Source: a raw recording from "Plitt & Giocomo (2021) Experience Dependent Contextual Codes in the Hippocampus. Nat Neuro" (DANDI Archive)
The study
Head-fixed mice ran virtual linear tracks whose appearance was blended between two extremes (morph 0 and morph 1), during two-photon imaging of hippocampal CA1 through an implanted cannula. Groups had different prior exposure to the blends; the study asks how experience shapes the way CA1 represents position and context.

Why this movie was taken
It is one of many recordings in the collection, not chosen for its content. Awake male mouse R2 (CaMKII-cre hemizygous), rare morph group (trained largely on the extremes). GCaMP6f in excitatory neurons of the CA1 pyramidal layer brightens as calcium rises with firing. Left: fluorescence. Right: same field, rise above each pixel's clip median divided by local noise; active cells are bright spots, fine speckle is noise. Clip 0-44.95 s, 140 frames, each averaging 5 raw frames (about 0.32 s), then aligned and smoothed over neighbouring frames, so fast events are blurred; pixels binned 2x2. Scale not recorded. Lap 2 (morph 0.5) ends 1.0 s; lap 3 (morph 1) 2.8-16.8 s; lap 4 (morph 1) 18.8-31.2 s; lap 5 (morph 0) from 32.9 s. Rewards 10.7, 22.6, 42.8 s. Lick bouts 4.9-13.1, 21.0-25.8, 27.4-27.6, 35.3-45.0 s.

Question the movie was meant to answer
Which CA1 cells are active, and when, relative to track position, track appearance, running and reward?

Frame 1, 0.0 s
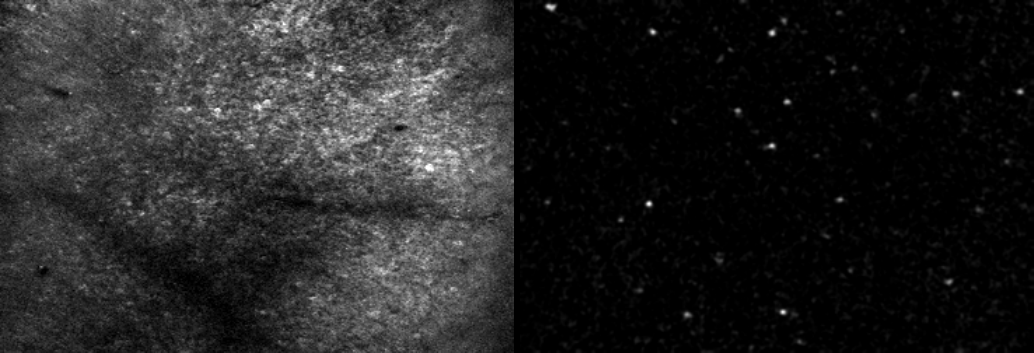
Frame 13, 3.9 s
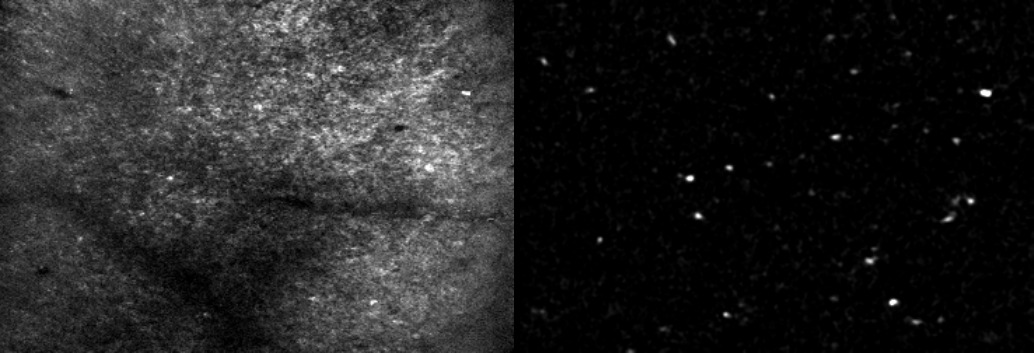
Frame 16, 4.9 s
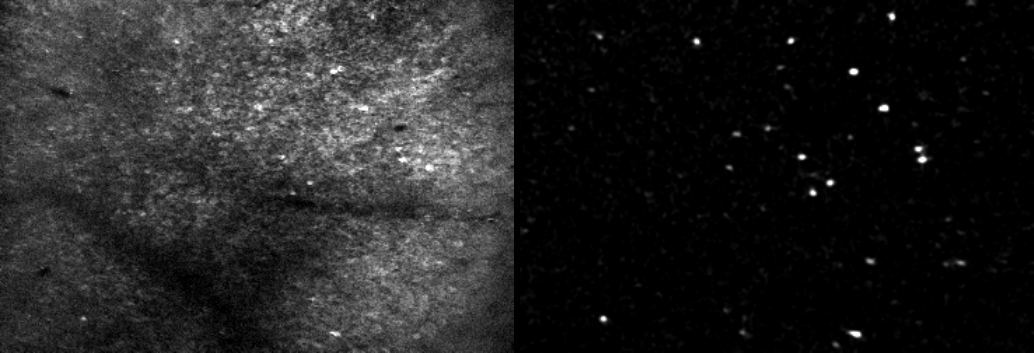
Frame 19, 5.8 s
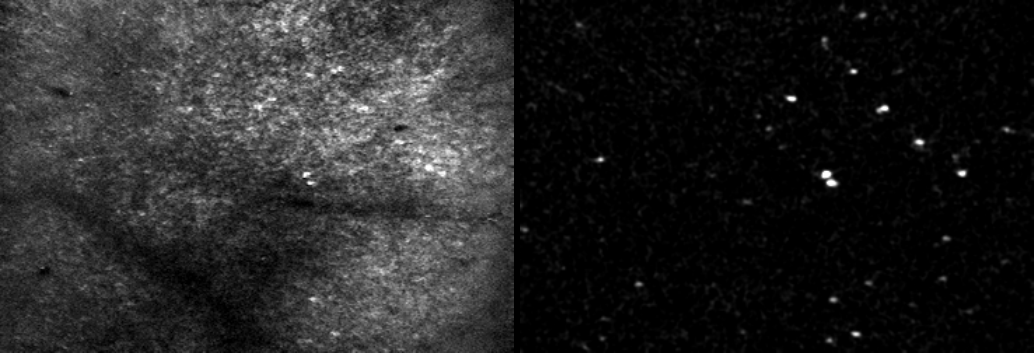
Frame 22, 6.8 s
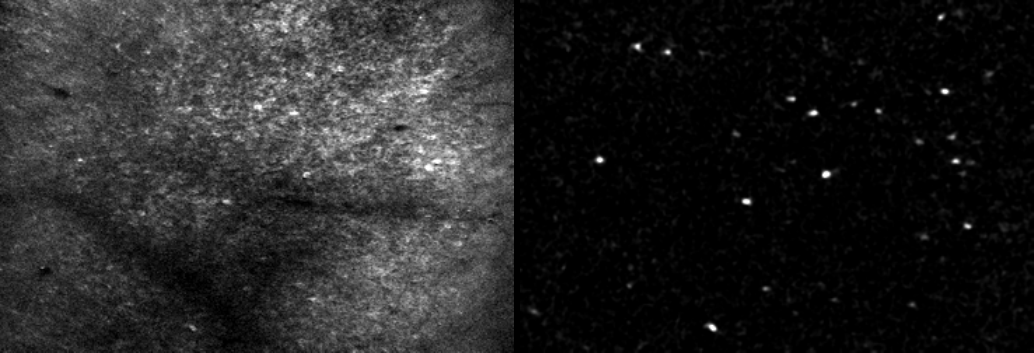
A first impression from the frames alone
The sustained stop cell appears to be the soma that is unusually bright at rest throughout the clip. Seen: the soma that stands out in raw fluorescence in practically every frame, earlier treated only as a baseline caution, lies at the same place as the cell with the 3.5 s rise. Inference: its long signal may partly reflect abnormal kinetics (high indicator expression, calcium buffering, an unhealthy or filled cell). Alternatively it may be a tonically active cell, with the stop raising its rate. The notes treat the two properties separately; linking them changes how far the long signal can be read as spiking.

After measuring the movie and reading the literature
A very bright cell fires during one stop
The nerve cell that glowed through one rewarded stop is also one of the brightest cells at rest, but in this single event its signal dipped and rose again before falling, which suggests repeated firing more than a sluggish sensor.

First, what could not be settled. The decisive test of this cell's kinetics is the decay of its own isolated transient, and it has none in the two sessions examined. Nuclear filling and expression level are hidden by clipping and binning. There is 1 event in 1 cell.

The first reader's link is right at this resolution: the CA1 cell that stays bright through a rewarded stop and the soma that stands out at rest share a pixel, at the 99.5th percentile of resting grey value among 200 spots.

The worry was that a cell heavily loaded with indicator reports calcium sluggishly. Part of the long plateau is display: the core clips in the activity panel. Edge pixels sag, then rise again about 3 s after onset. A new control asked whether whole-field brightening, about 1% at that moment, explains the second rise. In two of three regions it does not: left edge +0.146 and process +0.112, against maxima of 0.054 and 0.039 in other upswings. In the third, the only one never clipped, it could: 0.068 against 0.072. The process region may also include another cell. I therefore lower my confidence.

A single sluggish decay still fits poorly, and the final fall, 0.7-0.9 s, is faster than the first sag of 3.3 s. But the tail is about twice the clip median, between the 82nd and 95th percentile depending on comparison. A mild slowing, from buffering or tapering firing, is as likely as not. In that limited sense the reader's 'may partly reflect' survives; as the main cause it is not supported.

The other session of the same mouse registers well, and the soma is again the second strongest spot, yet shows no sustained event at a rewarded stop almost at the same place. Over both sessions it responds in 1 of 4 rewarded stops. 'Stop cell' is too strong. Bright cells do not decay slower in this clip (r = -0.01), though in one other movie, with another virus, the brightest fifth do.

Averaging five raw frames and smoothing blur events by about a third of a second and cannot make a 4 s one; the clip excerpt could hide other events. Reward, licking, place and a one-off event remain untested causes.

Nearest work opened is on CA1 place cells in immobility and reward-relative cells. The source paper could not be opened. The use is practical: judge such bright cells from unclipped pixels.

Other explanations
1. Abnormally slow kinetics as main cause: about 0.12. For: very bright; tail at the 82nd-95th percentile; in rec_15970314 brightness does go with duration (r = 0.42) and the brightest fifth decay slower (1.95 against 0.91 s). Against: second rise, and a final fall faster than the first sag (3.3 s). A minor slowing is about 0.5.
2. Tonically active cell whose rate rises at stops: about 0.08. For: high resting level. Against: active in 1 of 4 rewarded stops examined (3 in this clip, 1 in the other session); no baseline change with speed, though clipped. Constant tonic firing is untestable.
3. Display, focus or motion: about 0.05 for the whole event, perhaps 0.2 for the second rise alone. No rigid shift was found, but axial motion is not measured.
4. Indicator saturation: about 0.05. Against: the edges sag rather than hold.
Reward, licking, stop, place and a one-off event cannot be separated with 1 event. The core stays low on the 244 cm passes of laps 3 and 5; the lower-right edge reaches 0.19 on lap 3, when two neighbours light.

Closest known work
Nearest, opened in passages: PMC13400744, head-fixed mice, CA1 place cells keep encoding place during immobility, about half with more in-field firing in active immobility. Same: a CA1 cell active while the animal is stopped. Differs: not calcium imaging of one bright cell. Left as new: only this one cell's combination of high resting brightness and one long event.
PMC12229899 (opened in passages): reward-relative CA1 cells in virtual reality; a population over trials, here 1 of 4 rewards.
PMC12483510 (opened in passages): large transients at place field formation; whether a field followed is untestable here.
PMC9699699 (opened in passages): nuclear GCaMP, toxicity and altered signals in cortical neurons; the feared mechanism, not shown here.
PMC11265795 (only abstract opening seen): aberrant hippocampal calcium microwaves after viral expression; not one cell.

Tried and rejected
Right-panel core duration: clipped. Left-panel edge trace alone for the second rise: SD 261 units against a rise of about 350, inconclusive; raw-panel rises at the hump (0.5%, 5.0%, 5.3%) against maxima of 5.9%, 12.5%, 3.2% in other upswings are also inconclusive except for the process (the frame 39-40 and other upswings include noise). AR1 deconvolution: positive input to about frame 82 at all decays 0.6-1.5 s, but smoothed noise makes it only indicative. Process as independent evidence: weakened, since a spot near (166, 420) lights alone at 34.6 s and may be another cell. Core drop of 8 levels at 32-33 s: at fastest running and a whole-field minimum, probably motion. A second rise of at least 0.06 occurs in 2 of 98 strong sites by a simple rule that clipped cores, including this one, may fail. Right-panel gamma checked: log-log slope 1.27.

